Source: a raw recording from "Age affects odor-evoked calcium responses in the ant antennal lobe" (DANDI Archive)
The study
The authors image odour-evoked calcium in the antennal lobe of living clonal raider ants (Ooceraea biroi), asking whether odour coding differs between young, nurse-like ants (about two weeks) and older, forager-like ants (about two months). Ants received five general odorants, two alarm pheromones or paraffin oil solvent; odours were at 3% or 48%.

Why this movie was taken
It is one of many recordings in that comparison, not chosen for what it shows. A 61-day-old worker is given 48% propionic acid, a general odorant, triggered from 2.4 to 7.4 s. GCaMP6s (brighter when calcium rises) is in Orco-positive olfactory sensory neurons, whose axons end in the glomeruli. Right antennal lobe; up is lateral, right is anterior, though the picture may be rotated or mirrored. Top row: mean of 4 planes 25-70 µm deep; bottom: 4 planes 85-130 µm deep; glomeruli outside these are missed. Left: fluorescence, contrast set separately per row. Right: dF/F against the first 3 volumes (dark grey none, brighter a rise, black a fall). Two-photon, 40 volumes 1.21 s apart, 0-47.18 s; 0.385 µm per pixel. Planes are aligned in x and y only: depth shifts can give flicker or bright and dark mottling, and bleaching slow dimming.

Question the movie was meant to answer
Does calcium in the antennal lobe change around the odour, and if so where, when and for how long?

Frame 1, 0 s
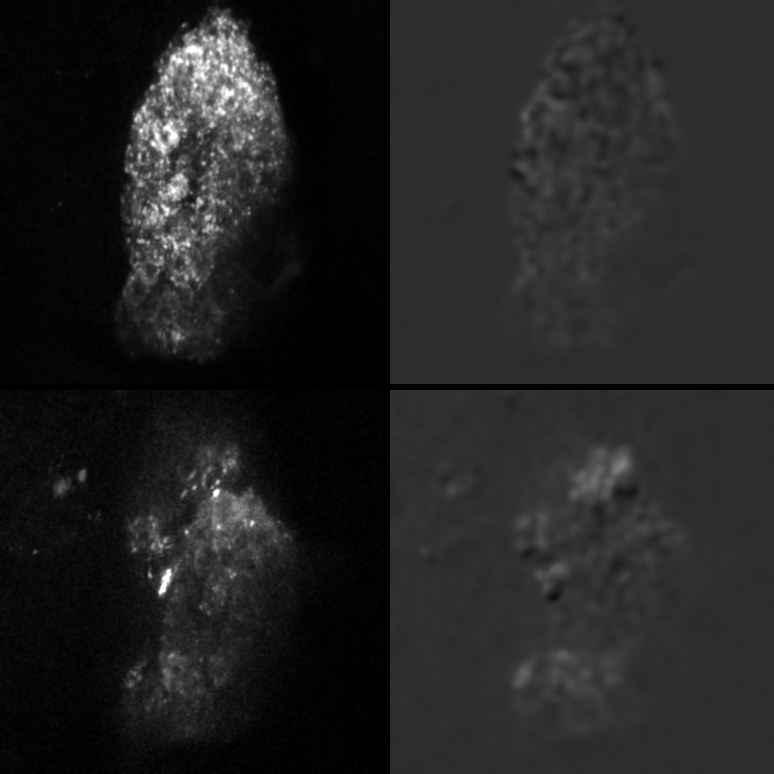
The antennal lobe is the ant brain's first relay for smell. Olfactory sensory neurons in the antenna send axons into it, and in insects generally, axons from neurons with the same receptor converge on one glomerulus, a knot of synapses shared with local interneurons and projection neurons. Clonal raider ants have roughly 500 glomeruli. Odour opens receptor-Orco channels, the neurons fire, and calcium enters their terminals, so GCaMP6s here reports the sensory input to each glomerulus, not the output neurons' activity. The test is which glomeruli in this 61-day-old worker take up calcium to concentrated propionic acid. Acids in many insects are also detected by ionotropic receptors, whose neurons need not express Orco and would then be invisible here.

The odour is still 2.4 s away, and the lobe is at rest. Resting GCaMP6s fills the superficial planes with densely packed, granular axon terminals, while deeper planes show sparser neuropil and a few very bright spots, possibly axon bundles. Superficial dF/F is nearly flat. Deep patches at the presumed lateral and medial ends look slightly raised, but several adjoin dark partners and this volume belongs to the baseline, so slight brain movement is likelier than firing, though spontaneous activity remains possible.

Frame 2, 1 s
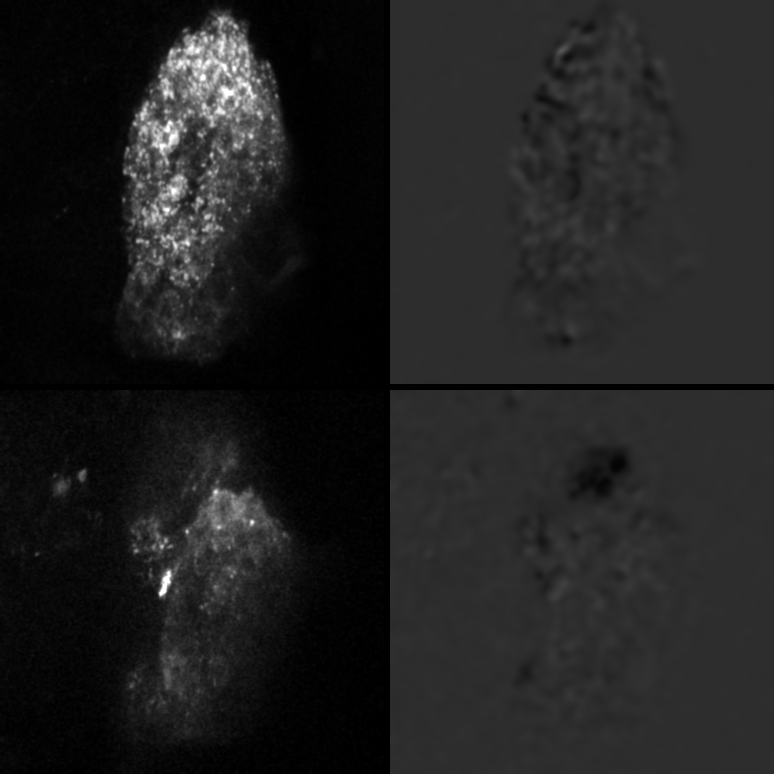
The lobe is still waiting for the odour, about 1.2 s away, and the sensory terminals show no convincing calcium signal. The one large change is in the deep planes, where the granular cluster at the presumed lateral end goes from above baseline to well below it and its bright terminals nearly vanish from the raw fluorescence. Firing that stopped should leave the resting outline of those terminals behind. Losing the outline itself suggests the tissue slid partly out of the deep planes, probably as the living ant's brain shifted with muscle or gut movement. The fainter deep medial patch also settles back to about baseline, which supports the movement reading of the first volume, although a brief spontaneous burst there cannot be excluded.

Superficial glomeruli keep their texture and show only fine mottling. Because the baseline averages these unsteady volumes, later rises in the deep lateral cluster will need caution.

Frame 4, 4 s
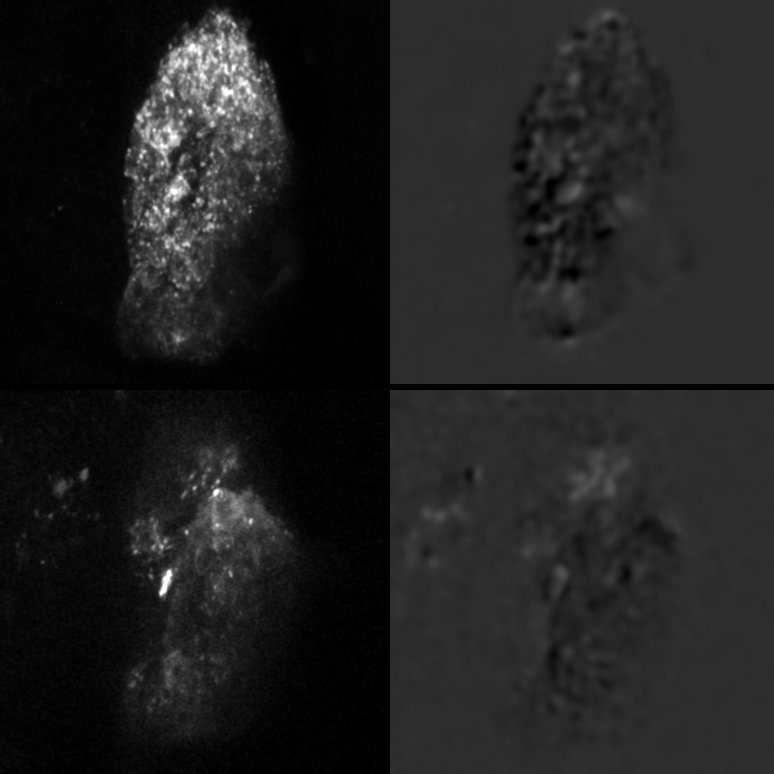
Propionic acid was triggered about 1.2 s ago, but the sensory terminals show no clear odour response yet. Part of that lag may be vapour travelling to the antenna. The lobe has mainly moved again. The deep lateral cluster, still low at 2 s, is back above baseline with its granular outline restored, and spots outside the lobe have come into view with it. Terminals that simply fired would brighten without revealing new structure, so the brain has probably slid back toward its starting depth.

The same shift best explains the dark mottling across the medial half of the superficial planes. Its grain is finer than a glomerulus, with bright and dark side by side, whereas inhibition of the terminals should dim whole glomeruli. Two compact rises, one mid-lobe and a fainter one at the presumed anterior edge, are closer to glomerular size and could be the first input. They need to grow or persist while the odour lasts to count.

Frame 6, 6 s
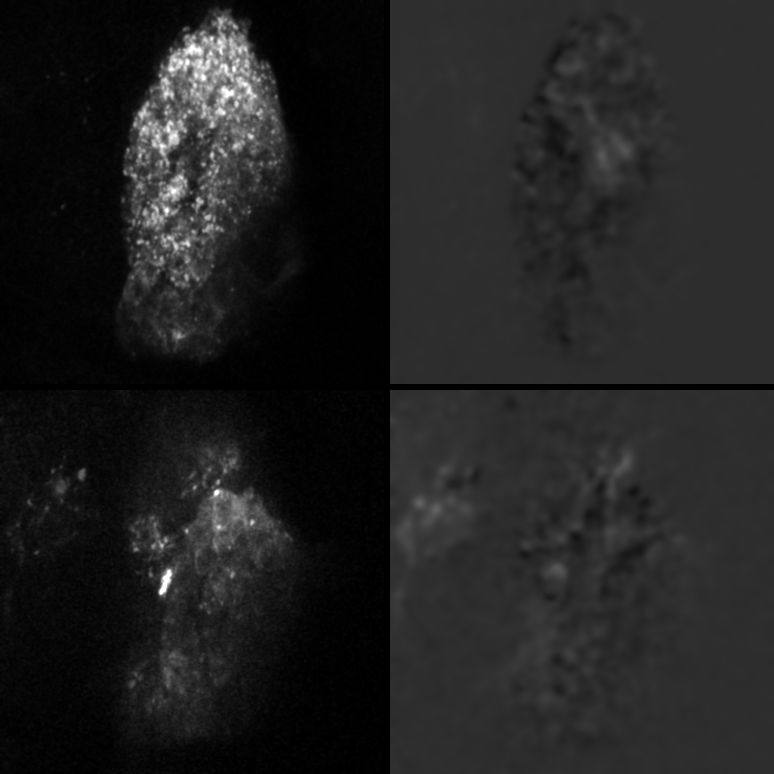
A small group of sensory terminals may now be taking up calcium, about 3.6 s after the trigger with the odour still on. The superficial neuropil between mid-lobe and the presumed anterior edge shows a soft rise, absent at 5 s, that looks broad enough to span one or a few glomeruli. It appears as the dark mottling eases, and no new structure is obvious there in the raw fluorescence, so receptor-driven firing is plausible. But it is faint and seen in only one volume, so it must persist to count. The two compact rises at 4 s were gone by 5 s, so they were probably movement.

The deep planes give no clear response. The lateral cluster's rise has shrunk to a streak among dark partners, and the spots posterior to the lobe brighten as more of them come into view, both fitting residual displacement. A rise on the brightest deep spot has lasted since 4 s, but a dark neighbour makes movement likely there too. Most Orco-positive input remains near rest.

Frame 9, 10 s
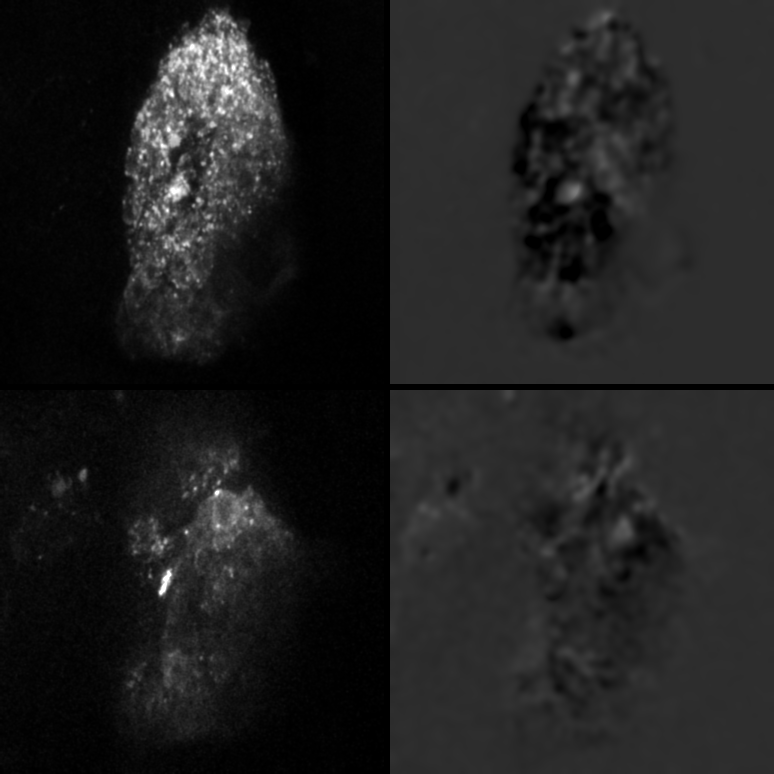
A small group of sensory terminals is now probably responding to propionic acid. The soft superficial rise between mid-lobe and the anterior edge grows to about 18% at 7 s, as the odour ends, then falls to about 12% at 8 s and 8% by 10 s. It spans roughly 18 by 14 µm, one or a few glomeruli, and keeps most of its resting texture, as expected if terminals already in view take up calcium during firing and then clear it, with GCaMP6s adding some lag. A second candidate, a compact patch in the deep neuropil medial to the lateral cluster, appears at 7 s and persists at 10 s; it is about glomerulus-sized but bordered by dark tissue.

The other large changes still look mechanical. The deep lateral cluster flares at 7 s and is near baseline by 8 s, too brief to trust in such an unstable place. By 10 s the medial and posterior superficial tissue has darkened in coarse blotches as raw texture is lost, so the brain has probably shifted in depth again. The bright mid-lobe clump repeats the 4 s pattern, so it is likely movement too.

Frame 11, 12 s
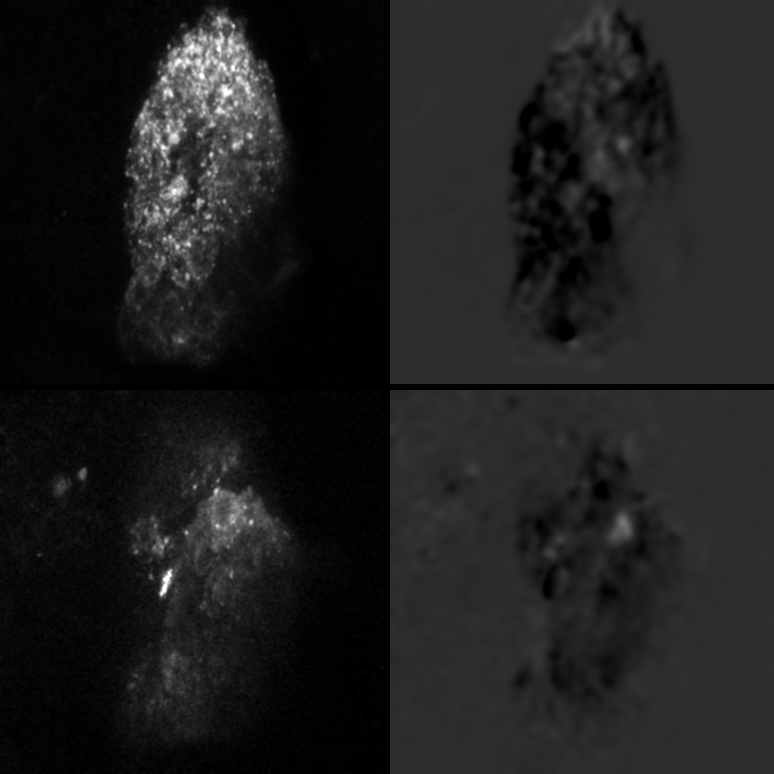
The probable odour response toward the anterior edge is fading slowly. The soft superficial rise is about 8% at 11 s and 5% at 12 s, still some 14 percentage points above its darkening surroundings nearly 5 s after the odour ended. GCaMP6s clearance with some propionic acid lingering around the antenna would give such a tail. In an ethanol trial of this same ant, a rise in one superficial glomerulus took about 8 s to halve.

The deep candidate is becoming stronger, but its timing fits less well. The compact patch medial to the lateral cluster brightens from 10 through 12 s, from about 10 to 19%, over a rounded, glomerulus-sized part of the neuropil. Clearance should make terminals fade after the odour, not brighten. Prolonged firing could sustain the growth, but so could tissue slowly drifting into better focus, and the tissue on the patch's lateral side has darkened. The mid-lobe clump drops below baseline, as expected for movement. Darkening persists along the posterior and medial tissue and reaches the anterolateral margin, while the brightest deep spot gains paired dark and bright edges. The brain therefore probably remains displaced, rather than these terminals being inhibited.

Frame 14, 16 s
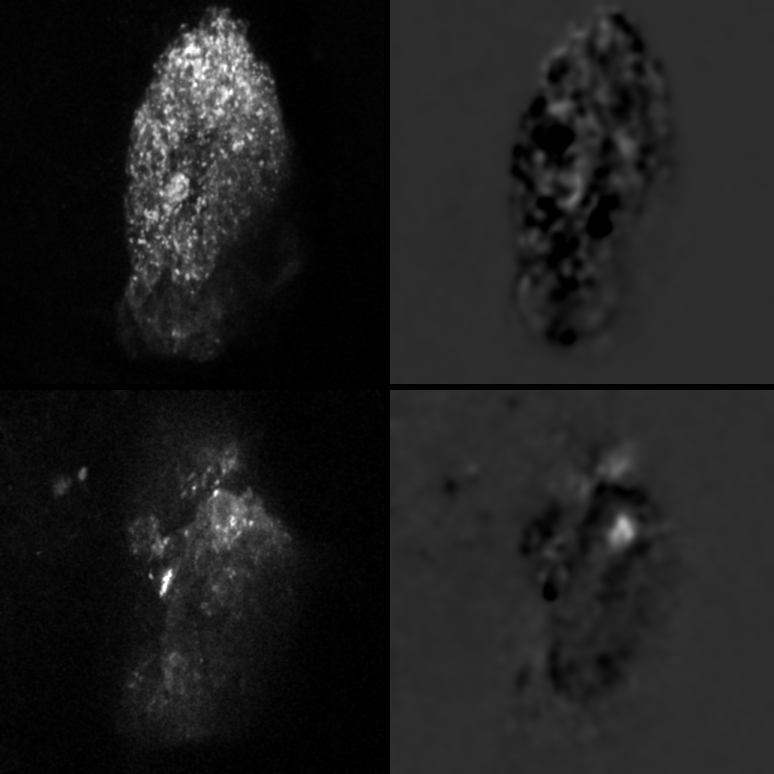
The soft superficial rise toward the anterior edge is back near baseline at 13 and 15 s, about 6 s after the odour ended, as calcium clearance from a brief response would predict. Mottling spreads over it by 16 s, so loss of focus may also contribute.

The deep glomerulus-sized patch keeps brightening, to about 32% at 13 s, 34% at 15 s and 42% at 16 s, and looks less like a simple odour response. It climbs in step with the granular lateral cluster, gaining most when the cluster rises at 13 and 16 s and almost pausing when the cluster falls at 15 s. Separate groups of sensory terminals would not be expected to change together like this, whereas tissue sliding through the planes would move both. The dark arc deepening along the patch's lateral side and the altered texture of the rounded neuropil beneath it fit that reading. Lingering propionic acid could still add a slow calcium rise underneath. The mid-lobe clump returns as a curved streak against dark partners, again suggesting displacement.

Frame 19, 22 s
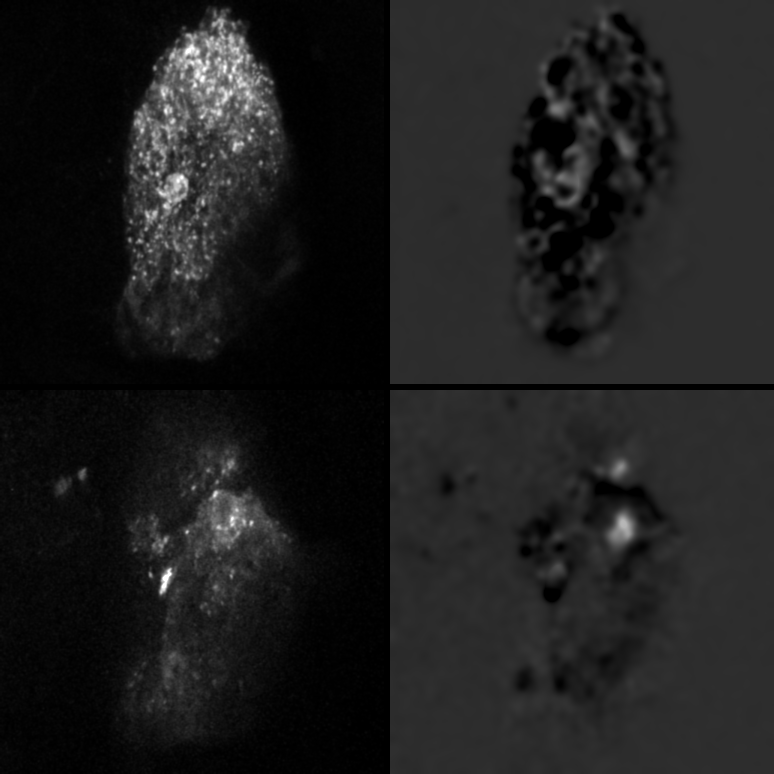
The deep glomerulus-sized patch now swings together with the lateral cluster, so movement of the brain probably dominates both. The cluster flares at 17 and 19 s and drops back at 18 and 21 s; the patch rises to about 59 and 64% at 17 and 19 s and falls to just over 40% at 18 and 21 s. Falls this large within one 1.2 s volume are quick for GCaMP6s clearance, and independent sensory inputs would be unlikely to flicker in step, so the brain is probably rocking in depth.

Between these swings the patch does not decay, remaining near 45% at 22 s, over 14 s after the odour ended. Propionic acid could still be driving its terminals, but a lasting displacement looks more likely: the dark arc along its lateral side has sharpened into a continuous band, pairing loss with gain. The patch is therefore weak evidence for odour coding.

Superficial mottling eases from 18 to 21 s, then abruptly deepens at 22 s as the mid-lobe clump takes on a sharper, ring-like outline, which fits another shift. No new glomerulus gives a convincing calcium rise.

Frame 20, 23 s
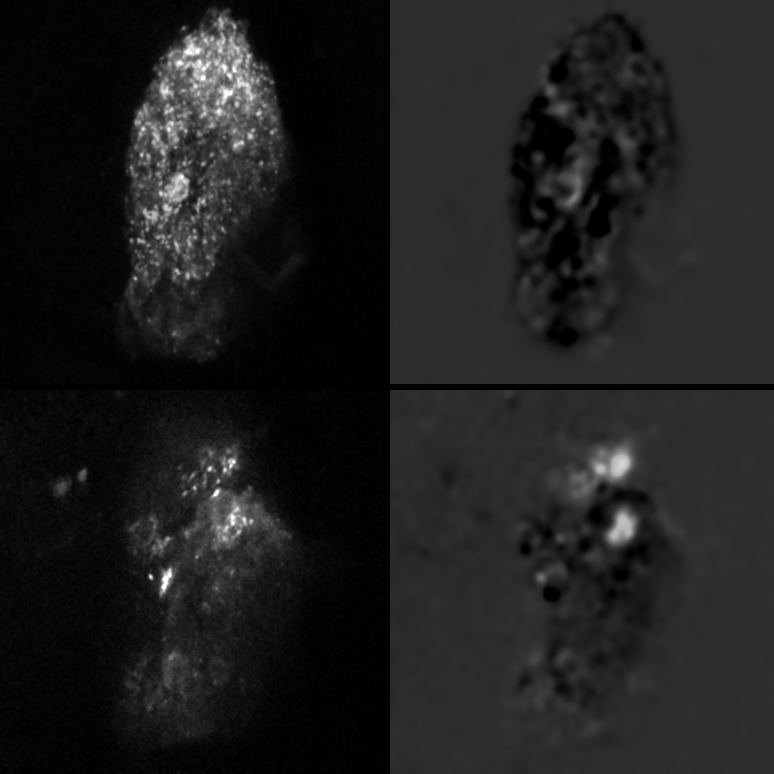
The lobe has probably shifted in depth again, about 15.6 s after the odour ended; a new bout of sensory firing is the less likely reading. The deep lateral cluster flares into two strong spots with a fainter patch posterior to them, and in the raw fluorescence it resolves into many separate bright terminals that were dim or absent at 22 s. Calcium entry would mostly brighten terminals already in view. Terminals at the medial end of the deep planes also gain texture, and the superficial mottling eases toward the lateral end, so distant regions change together within one volume, as whole-tissue motion would do.

The glomerulus-sized patch brightens in step with the cluster, from about 45 to 63%, and changes shape, while the neuropil beneath it turns from smooth to granular and the dark band beside it breaks up. Its signal therefore seems to depend on which tissue lies in these planes, further weakening the case for sustained propionic acid input, though some real calcium beneath the movement remains possible.

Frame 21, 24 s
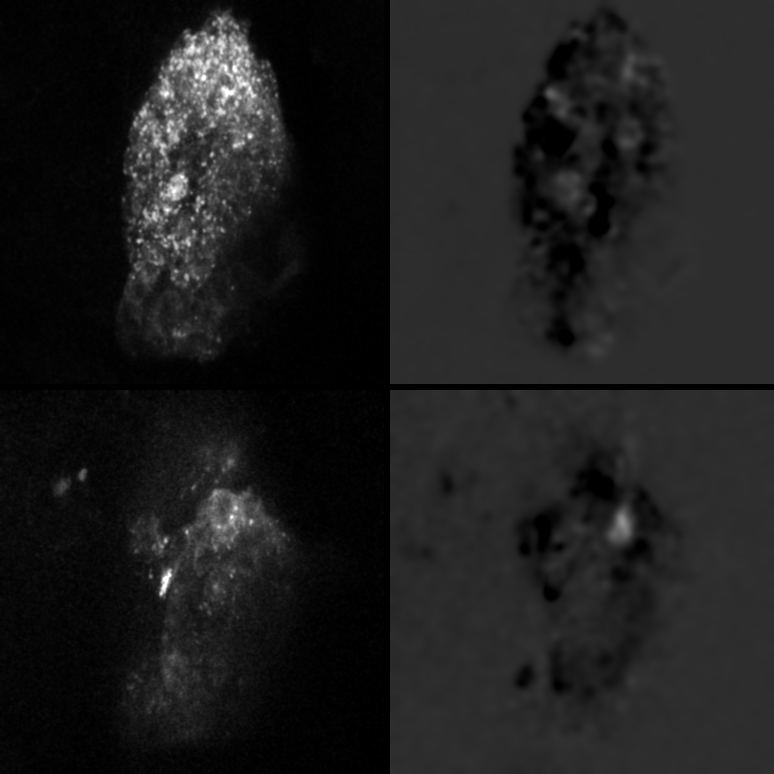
The brain has probably slid back in depth, about 16.8 s after the odour ended, undoing most of the 23 s change. The deep lateral cluster goes from its strong flare to below baseline within one volume, and its separate terminals nearly vanish from the raw fluorescence. GCaMP6s usually takes longer than 1.2 s to fade, and terminals that merely stopped firing would keep their resting outline. The posterior deep neuropil and medial end darken in the same volume, as whole-tissue motion would produce.

The glomerulus-sized patch dims and narrows but stays above baseline, as its neuropil returns from granular to the smoother, rounded look of 22 s. Its extra brightness at 23 s therefore came mostly from displaced tissue. The remaining rise could be slow drift or lingering sensory calcium, and this volume does not separate them. Superficial glomeruli keep their dark mottling, the mid-lobe streak softens, and faint new patches nearer the lateral end are too brief to count as input.

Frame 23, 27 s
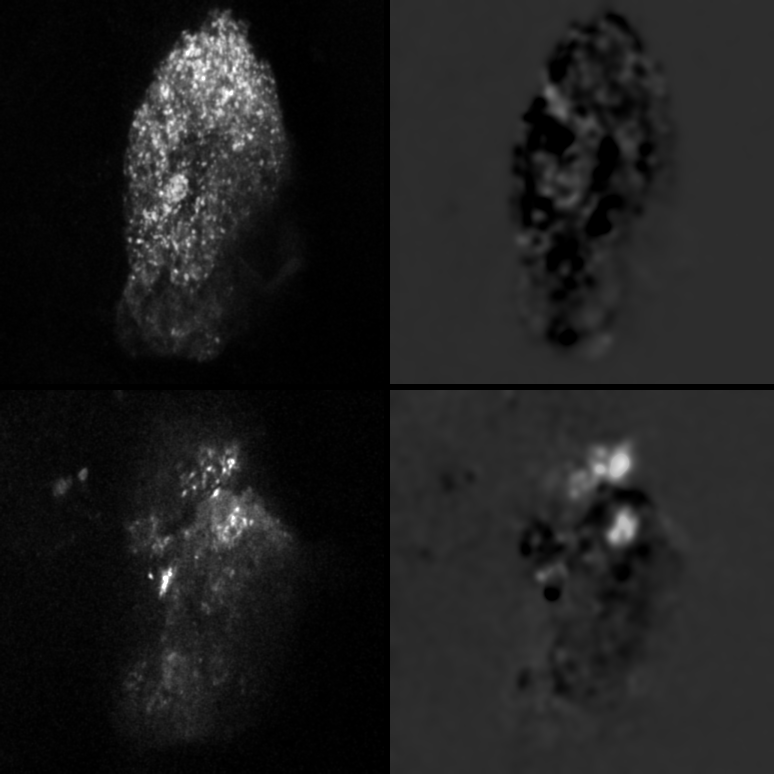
The ant's brain has probably slid back toward the depth it held at 23 s, and the sensory terminals give no convincing sign of new firing about 19 s after the odour ended. At 25 s the deep lateral cluster stays mostly below baseline, with a small rise at its outer anterior edge. By 27 s it flares and resolves again into separate bright terminals, while the neuropil under the glomerulus-sized patch turns granular and the patch brightens. The dark medial tissue eases in the same volume.

This return of the 23 s pattern across separate regions favours repeated tissue motion, perhaps from muscle or gut contractions, over synchronous receptor input, although spontaneous bursts in the cluster remain possible. Sampling every 1.21 s could hide a faster rhythm. The patch stays raised in both positions, so slow drift or residual calcium could still contribute. Superficial terminals show no broad rise, only persistent mottling and a returning mid-lobe streak.

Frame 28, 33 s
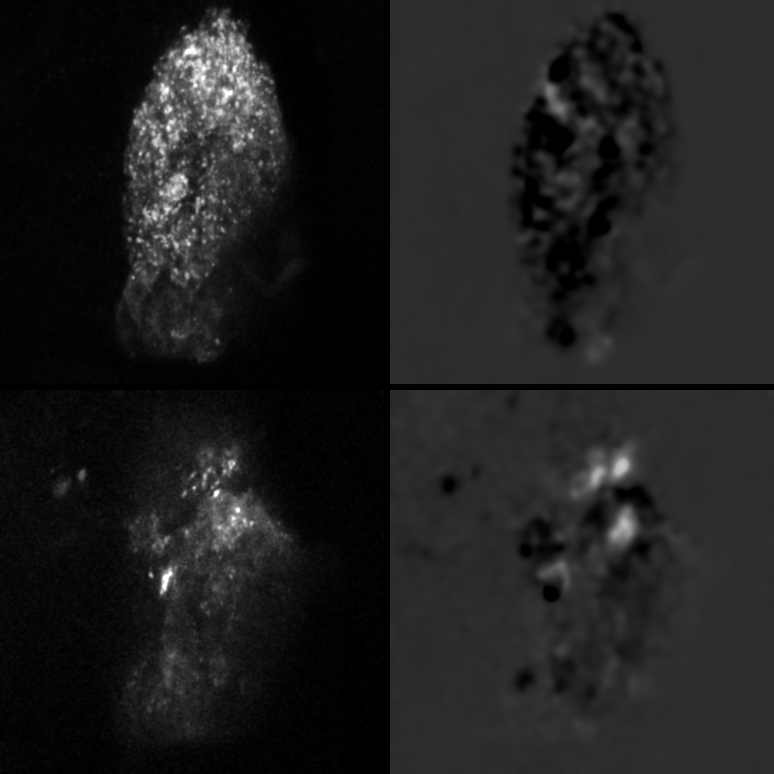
The ant's brain is probably still rocking in depth, though in smaller steps, and the sensory terminals show no new odour-driven firing about 25 s after the odour ended. The deep lateral cluster stays above baseline, with its separate terminals resolved in raw fluorescence throughout. Even so, its rise falls by more than half at 28 s, recovers at 29 to 30 s and is about a third weaker at 31 to 33 s.

The glomerulus-sized patch follows these changes, dipping at 28 s, recovering at 29 s and dimming to about 45% by 31 to 33 s. The shared wobble again favours a common mechanical cause. The patch's partial fading could include slow calcium clearance, but its dark lateral band persists. The brightest deep spot keeps a bright arc against a dark edge, and a spot posterior to the lobe darkens, both fitting residual displacement. Superficial glomeruli remain mottled, without a broad rise; a narrow streak has brightened along the posterior edge against dark neighbours, which also looks like tissue entering the planes.

